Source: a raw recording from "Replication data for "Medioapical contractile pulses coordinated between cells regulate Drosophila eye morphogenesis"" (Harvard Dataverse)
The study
The authors film the apical surface of the retina in intact, living Drosophila pupae, through the opened pupal case, while the cell lattice is remodelling. They study actomyosin in the middle of each cell's apical face (medioapical), as opposed to its junctions. Each ommatidium has four central cone cells and two primary pigment cells, framed by secondary (edge) and tertiary (corner) lattice cells and bristles.

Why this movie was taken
It is one of several recordings in which a 740 nm two-photon laser was aimed at the medioapical network of a single lattice cell, here a secondary one. The eye is wild type apart from the reporters (inferred). Grey is Utr-GFP, marking F-actin (inferred); only one of two recorded channels was deposited. The laser acted after the 5th frame, between about 4 and 5 s (the paper gives 6 s); the target is not marked. 89 frames, 1.0 s apart, 0 to about 88 s; 0.085 µm per pixel; 63x confocal, single optical plane. Exact age is not recorded. Frames were lightly smoothed; straight black borders are probably from drift correction, and overall brightness can change with bleaching or focus.

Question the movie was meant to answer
What happens to the targeted cell, its F-actin and its neighbours after the laser is aimed at its medioapical network?

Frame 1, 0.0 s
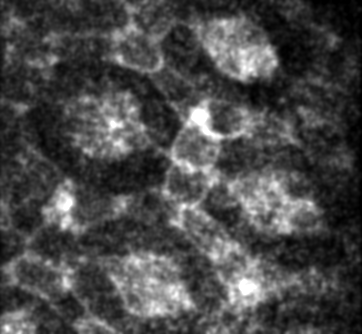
The pupal retina is an epithelium of ommatidia tiled within a shared lattice. In this frame the mottled, F-actin-rich islands are probably the cone-cell clusters, each surrounded by a darker zone that fits the two primary pigment cells, whose apical faces carry much less Utr-GFP here. Between neighbouring ommatidia run narrow lattice cells, some outlined by junctional F-actin as a chain of small rounded or elongated profiles. Three intensely labelled spots, spaced around the lower ommatidium, are probably bristle cells, which pack actin densely.

Each lattice cell has two connected contractile systems: a belt of actomyosin along its adherens junctions, and a medioapical meshwork spanning its free surface. In other epithelia such meshworks assemble and disassemble in pulses (every 90 to 360 s in the fly amnioserosa, PMC4656187), pulling the junctions inward against tension from neighbours. If that holds here, cutting the meshwork should let the targeted cell's apical face widen. Little change would suggest that it carries little load, or that the cut failed.

The tissue is still uncut. Medial F-actin is uneven between lattice cells: some have dim centres inside clear rims, while the elongated cell leading to the lower bristle, plausibly a secondary cell, holds a dense patch along its length. Such differences could reflect different pulse phases, but one frame cannot show that, nor which cell will be hit.

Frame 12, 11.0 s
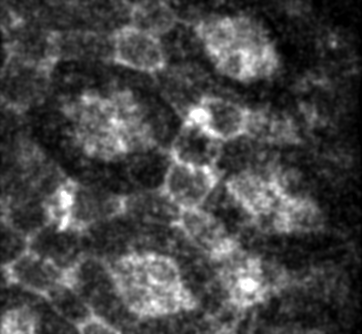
The lattice cell directly beneath the upper bristle is almost certainly the target, since no other cell loses F-actin like this. Its medial meshwork still carried mottled Utr-GFP at 4 s, had lost about a third of its signal by 5 s, and by 11 s is down to about half, with a small F-actin-poor hole mid-apex. The belt of junctional F-actin around it persists, and so does a small F-actin strand just inside the junction away from the large ommatidium, so the damage is confined to part of the medial network. Bleaching alone should dim the cell only while the laser is on; continued loss over the next 6 s fits severed filaments recoiling or disassembling as well.

So far the mechanical response is slight: the cell's outline has hardly widened, within flicker. Either this meshwork bore little load at that moment, or the intact junctional belt and viscous drag are slowing the expansion.

The next lattice cell below, probably a tertiary cell because it sits where three ommatidia meet, looks a little rounder, with slightly more medial F-actin, while the elongated cell's actin has gathered into a smaller patch near the lower bristle. Both could be ordinary pulsing rather than responses to the cut.

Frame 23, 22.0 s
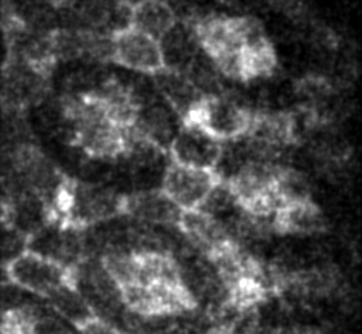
The targeted cell keeps losing medial F-actin about 17 s after the cut. The small mid-apical hole gives way to a dim area filling most of the space inside the junctional belt, and by 20 to 22 s the medial signal is close to the low level of the neighbouring pigment cells. Simple bleaching should fill in from the edges as unbleached probe and new filaments arrive, so a widening, deepening gap favours the remaining meshwork retracting toward the junctions or disassembling. Only the small strand inside the junction away from the large ommatidium stays. The faint mottling in the middle at 22 s is too close to flicker to call regrowth.

The junctional belt remains continuous, and the apex has begun to widen, by roughly a tenth since the cut, mostly because the junction away from the large ommatidium has moved outward. Slow, small release fits a belt that still bears load and neighbours that resist, with viscous drag setting the pace.

The lattice cell below keeps its size and rim, with fluctuating medial actin, and the elongated cell retains its patch near the lower bristle. Neither shows a clear response to the cut.

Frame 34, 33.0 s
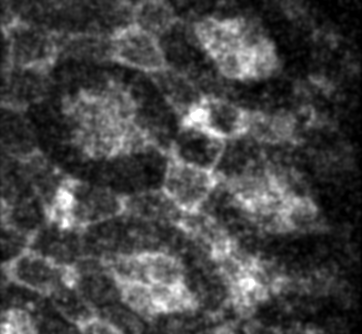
The targeted cell has not rebuilt its medial meshwork about 28 s after the cut. Its signal goes on falling slowly from 24 to 33 s, so the faint mottling at 22 s was not the start of regrowth. Bleaching alone looks unlikely now, because the loss has continued long after the laser stopped while the belt around the gap still carries Utr-GFP. Filaments have probably been lost, though a bleached probe pool in so small a cell could still contribute.

The cell's apex is now visibly wider, by something like 15%, with the junction away from the large ommatidium straighter, sharper and displaced outward. Two uncut lattice cells away from the cut change by only a few percent, so tissue drift or focus is unlikely to explain it. A medial network that had been pulling this junction inward would give this slow release; neighbours pulling outward could add to it.

The neighbour below gains a little medial F-actin by 31 to 33 s without changing size, and the elongated cell's patch tightens around 28 s, both compatible with ordinary pulsing.

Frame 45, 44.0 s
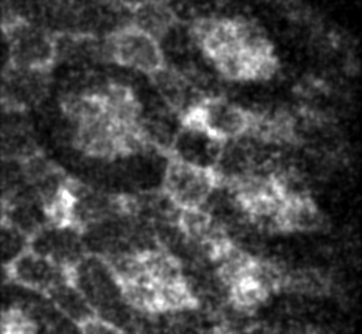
The targeted cell still has not replaced its medial meshwork about 39 s after the cut, and its apex keeps expanding. Its outline goes from angular at 33 s to rounder by 38 to 42 s while its area climbs to about a fifth above the uncut value. Rounding together with gradual growth would fit an apex whose shape is now set mainly by the junctional belt and outward pull from its neighbours, with little internal pull on individual junctions. A lattice cell far from the cut also rounds by 44 s as junctions soften across the field, so focus could contribute to the shape, but uncut cells do not grow in step.

The F-actin speck inside the belt at 44 s, on the side away from the large ommatidium, belongs to the strand that has stood there since before the cut and moves outward with the junction. It is a surviving remnant of the medial network, not reassembly.

The neighbour below keeps its size while its medial and junctional F-actin fluctuate. The elongated cell may include a separate small cell at its upper end, since a ring-like F-actin outline appears there at 37 and 44 s.

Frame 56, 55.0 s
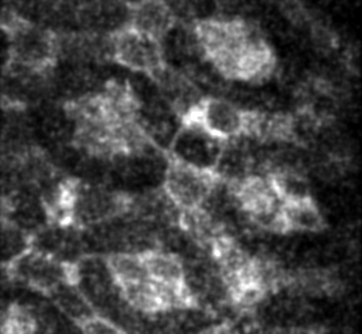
The targeted cell still has no lasting medial meshwork about 50 s after the cut. The surviving strand near the junction away from the large ommatidium remains, and other specks, such as one nearer mid-apex, stay near flicker level, so there is no sign of reassembly. The junctional belt stays continuous, and the apex has gone on widening, to about a quarter above its uncut area. Junctions elsewhere sharpen by 53 to 55 s, so focus may explain the sharper sides, but not the steady growth.

The neighbour below begins to give way. It goes from rounded to tapered by 48 s, and by 55 s its apex is roughly a tenth smaller, as the junction it shares with the targeted cell shifts into it. Its medial F-actin holds steady. Having lost its inward pull, the targeted cell may be yielding to a neighbour that still contracts, or expanding against it; the junction's movement looks the same either way.

The ring at the upper end of the elongated cell dissolves into diffuse F-actin after 44 s, so that cell boundary is doubtful.

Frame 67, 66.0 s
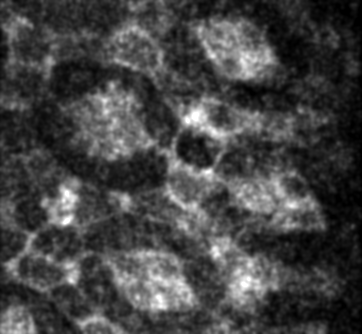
The targeted cell still goes without a medial meshwork about 61 s after the cut, and its apex is now close to a third larger than before it. Its centre stays dim from 57 to 66 s, apart from the surviving strand near the outer junction, while its junctional belt remains continuous and is pushed outward on the outer side and toward the neighbour below. Expansion this slow suggests that the meshwork had been helping to hold the apex small, and that the belt and neighbours limit how fast it relaxes. An uncut or sham-treated target would be needed to exclude an ordinary pulse.

The neighbour below is shrinking at the same time. Its apex loses perhaps another tenth, and from about 60 s its medial F-actin becomes denser, with a thicker band beneath the shared junction. Active contraction of its own meshwork, taking advantage of a weakened partner, would do this. So would passive squeezing, since the same actin in a smaller apex looks denser.

At the upper end of the elongated cell, an F-actin ring reappears at 57 to 59 s, while a compact patch holds farther along it by 60 to 66 s. The ring makes a separate small apical profile plausible again, though transient medial actin within one cell would look similar.

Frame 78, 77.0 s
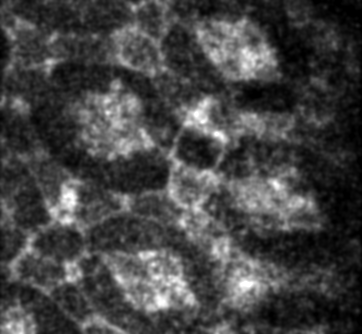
The targeted cell still has no lasting medial meshwork about 72 s after the cut, while its junctional F-actin belt stays continuous. Faint specks at 70 to 72 s do not build into a network, and the old strand near the outer junction fades and comes to lie closer to the belt. The cell therefore keeps its junctional actin without re-establishing the medial pool, as if the two are maintained at least partly independently.

Its apex goes from rounded at 70 s to more angular by 75 to 77 s and remains about a third larger than before the cut, with the gain now greatest toward the neighbour below. The sharper edges at 77 s are shared by the pigment-cell border of the ommatidium below, so a small focus shift contributes to the shape, but the enlargement has built up over the whole minute.

The neighbour below is by now about a quarter smaller than at the start, with a mottled, denser medial F-actin mesh. The two cells thus change in opposite directions across their shared junction. The small dim profile beside the upper bristle, which also borders the target, has shrunk by about a tenth and loses its clear rim, from local actin filling, compression or focus.

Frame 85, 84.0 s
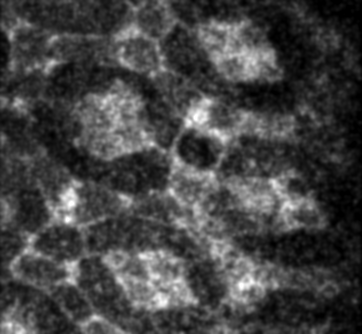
The targeted cell stays enlarged about 79 s after the cut with its medial meshwork still missing. Its apex goes from angular at 77 s to rounder by 82 to 84 s, but its area holds at a third or more above the uncut value, so the widening is sustained rather than a passing fluctuation. By 84 s, F-actin occupies more of the corner nearest the bristle-side junction, leaving a rounder gap. This could be cortical actin along the belt, but junctions sharpen across the field in the same frame, so a focus shift may explain it.

The neighbour below remains compressed or contracted, about a quarter smaller than at the start. It loses its clear ring of F-actin after about 80 s; its signal becomes more diffuse and its lower border merges with the elongated cell, which makes its exact outline uncertain. The elongated cell's compact patch only flickers. The neighbour's dense medial actin still fits either its own contraction or squeezing by the enlarged cell.

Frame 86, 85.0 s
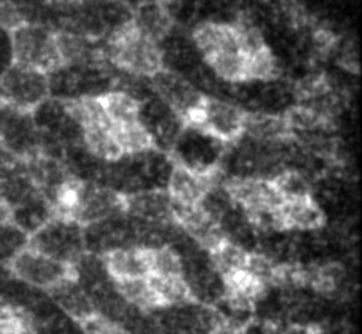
The targeted cell still lacks its medial meshwork about 80 s after the cut and remains enlarged. The other changes in this one second are too widespread and too fast to be actin remodelling: the whole field brightens by about 30%, junctional outlines soften in several distant lattice cells while others come into view, one cell's sharp rim gives way to a diffuse medial mesh, and cone-cell actin changes texture. The optical plane has probably jumped, though in which direction the images do not establish.

That makes the persistent gap more informative. Uncut lattice cells now show mottled medial F-actin, but the targeted cell's centre stays dim, so its depletion probably spans both planes. The thicker F-actin along its lower edge cannot be called regrowth, and its outline cannot be compared directly with the previous second.

The neighbour below shows a fuller medial mesh in this plane, which for the same reason is not evidence of new assembly. The small profile beside the upper bristle has a clearer rim again, so focus accounts for at least part of its earlier fading.

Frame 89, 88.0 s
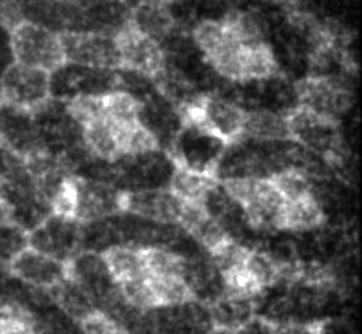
The targeted cell ends the movie about 83 s after the cut with its medial meshwork still missing and its junctional belt intact. The view stays in the new optical plane it jumped to at 85 s and does not return to the earlier one by 88 s, so sharpening rims and mesh in distant cells over these seconds are not a trustworthy sequence. The targeted cell's centre stays dark throughout, which strengthens the case for real filament loss over a focus effect. Its apex goes from round to angular by 88 s, and the thick F-actin along its lower edge resolves into bright junctional corners, so it was probably belt rather than regrowth.

The neighbour below holds dense F-actin beneath the shared junction, and its outline is too indistinct in this plane to measure.

Overall, the cell lost medial F-actin and then widened slowly, to about a third above its starting area before the plane changed, while the lattice cell below shrank by about a quarter. This fits a meshwork that had been holding the apex small against its surroundings. The belt and neighbours slow the release, and without a myosin signal or an uncut control the movie cannot separate passive relaxation from active contraction of the neighbour.

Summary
Lattice cells combine a junctional actomyosin belt with a medioapical meshwork that can pull the belt inward. Before the cut (0 to 4 s), the target, the lattice cell beneath the upper bristle, had mottled medial F-actin inside a clear belt. By 5 s it had lost about a third of this signal, by 11 s about half, and the loss continued until about 30 s, when the centre was as dim as a pigment cell. A small strand near the junction away from the large ommatidium survived for about 70 s; no new network formed, and the centre was still dark at 88 s. The belt persisted throughout. The apex widened slowly and steadily, by roughly a tenth at 22 s, a fifth at 44 s and a third by about 80 s, mostly by outward movement of the outer junction and of the junction shared with the cell below. That lower neighbour, probably a tertiary cell, kept its size until about 45 s, then shrank by about a quarter by 77 to 84 s as its medial F-actin became denser. Two uncut lattice cells farther away varied by less than a tenth. At 85 s the field brightened abruptly and changed plane, so the last four frames cannot be compared with the rest.

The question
The movie answers most of it. The target loses medial F-actin and does not rebuild it within about 83 s, while its junctional belt survives. Loss beyond bleaching is likely, because it continues for some 25 s after the laser and the gap persists when the plane changes and uncut cells show medial mesh. The cell's apex expands slowly, and the lattice cell below it later shrinks. This supports a medial meshwork that helps hold the apex small. In three sister recordings the dark gap likewise goes on enlarging for tens of seconds after the laser. The movie does not show how much load the meshwork carried, because no fast junctional recoil is visible and an ordinary pulse in either cell could contribute. The unmarked target, single plane, indistinct bristle-side border and lack of a sham-treated target or a myosin signal limit the answer.

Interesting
1. The neighbour below shrank only after the target had begun to widen, and its medial F-actin became denser from about 60 s. It could be contracting against a weakened partner, responding to altered force across the shared junction, being squeezed, or merely pulsing; the density rise is about what crowding the same actin into a smaller apex would give. Confidence is moderate in the opposite area changes, low in the cause. Compare area, medial actin and myosin in neighbours across many cut and sham-irradiated cells.

2. The target kept its belt and a medial remnant but failed to rebuild its medial pool. Separate regulation of assembly at the two sites, or local damage to nucleators or membrane, could explain this. Confidence is moderate in the pattern, low in the cause. Test with longer z-stacks, a membrane marker, bleaching without cutting, and Rho, formin and myosin reporters.

3. Cone-cell F-actin in the large ommatidium looks radial around a bright centre at 0 s and more even by 33 s, and the centre fades gradually rather than pulsing. Cone cells may be remodelling their medial actin, though slow focus drift could mimic this. Confidence is low. Film uncut eyes in z-stacks with myosin and junction markers.

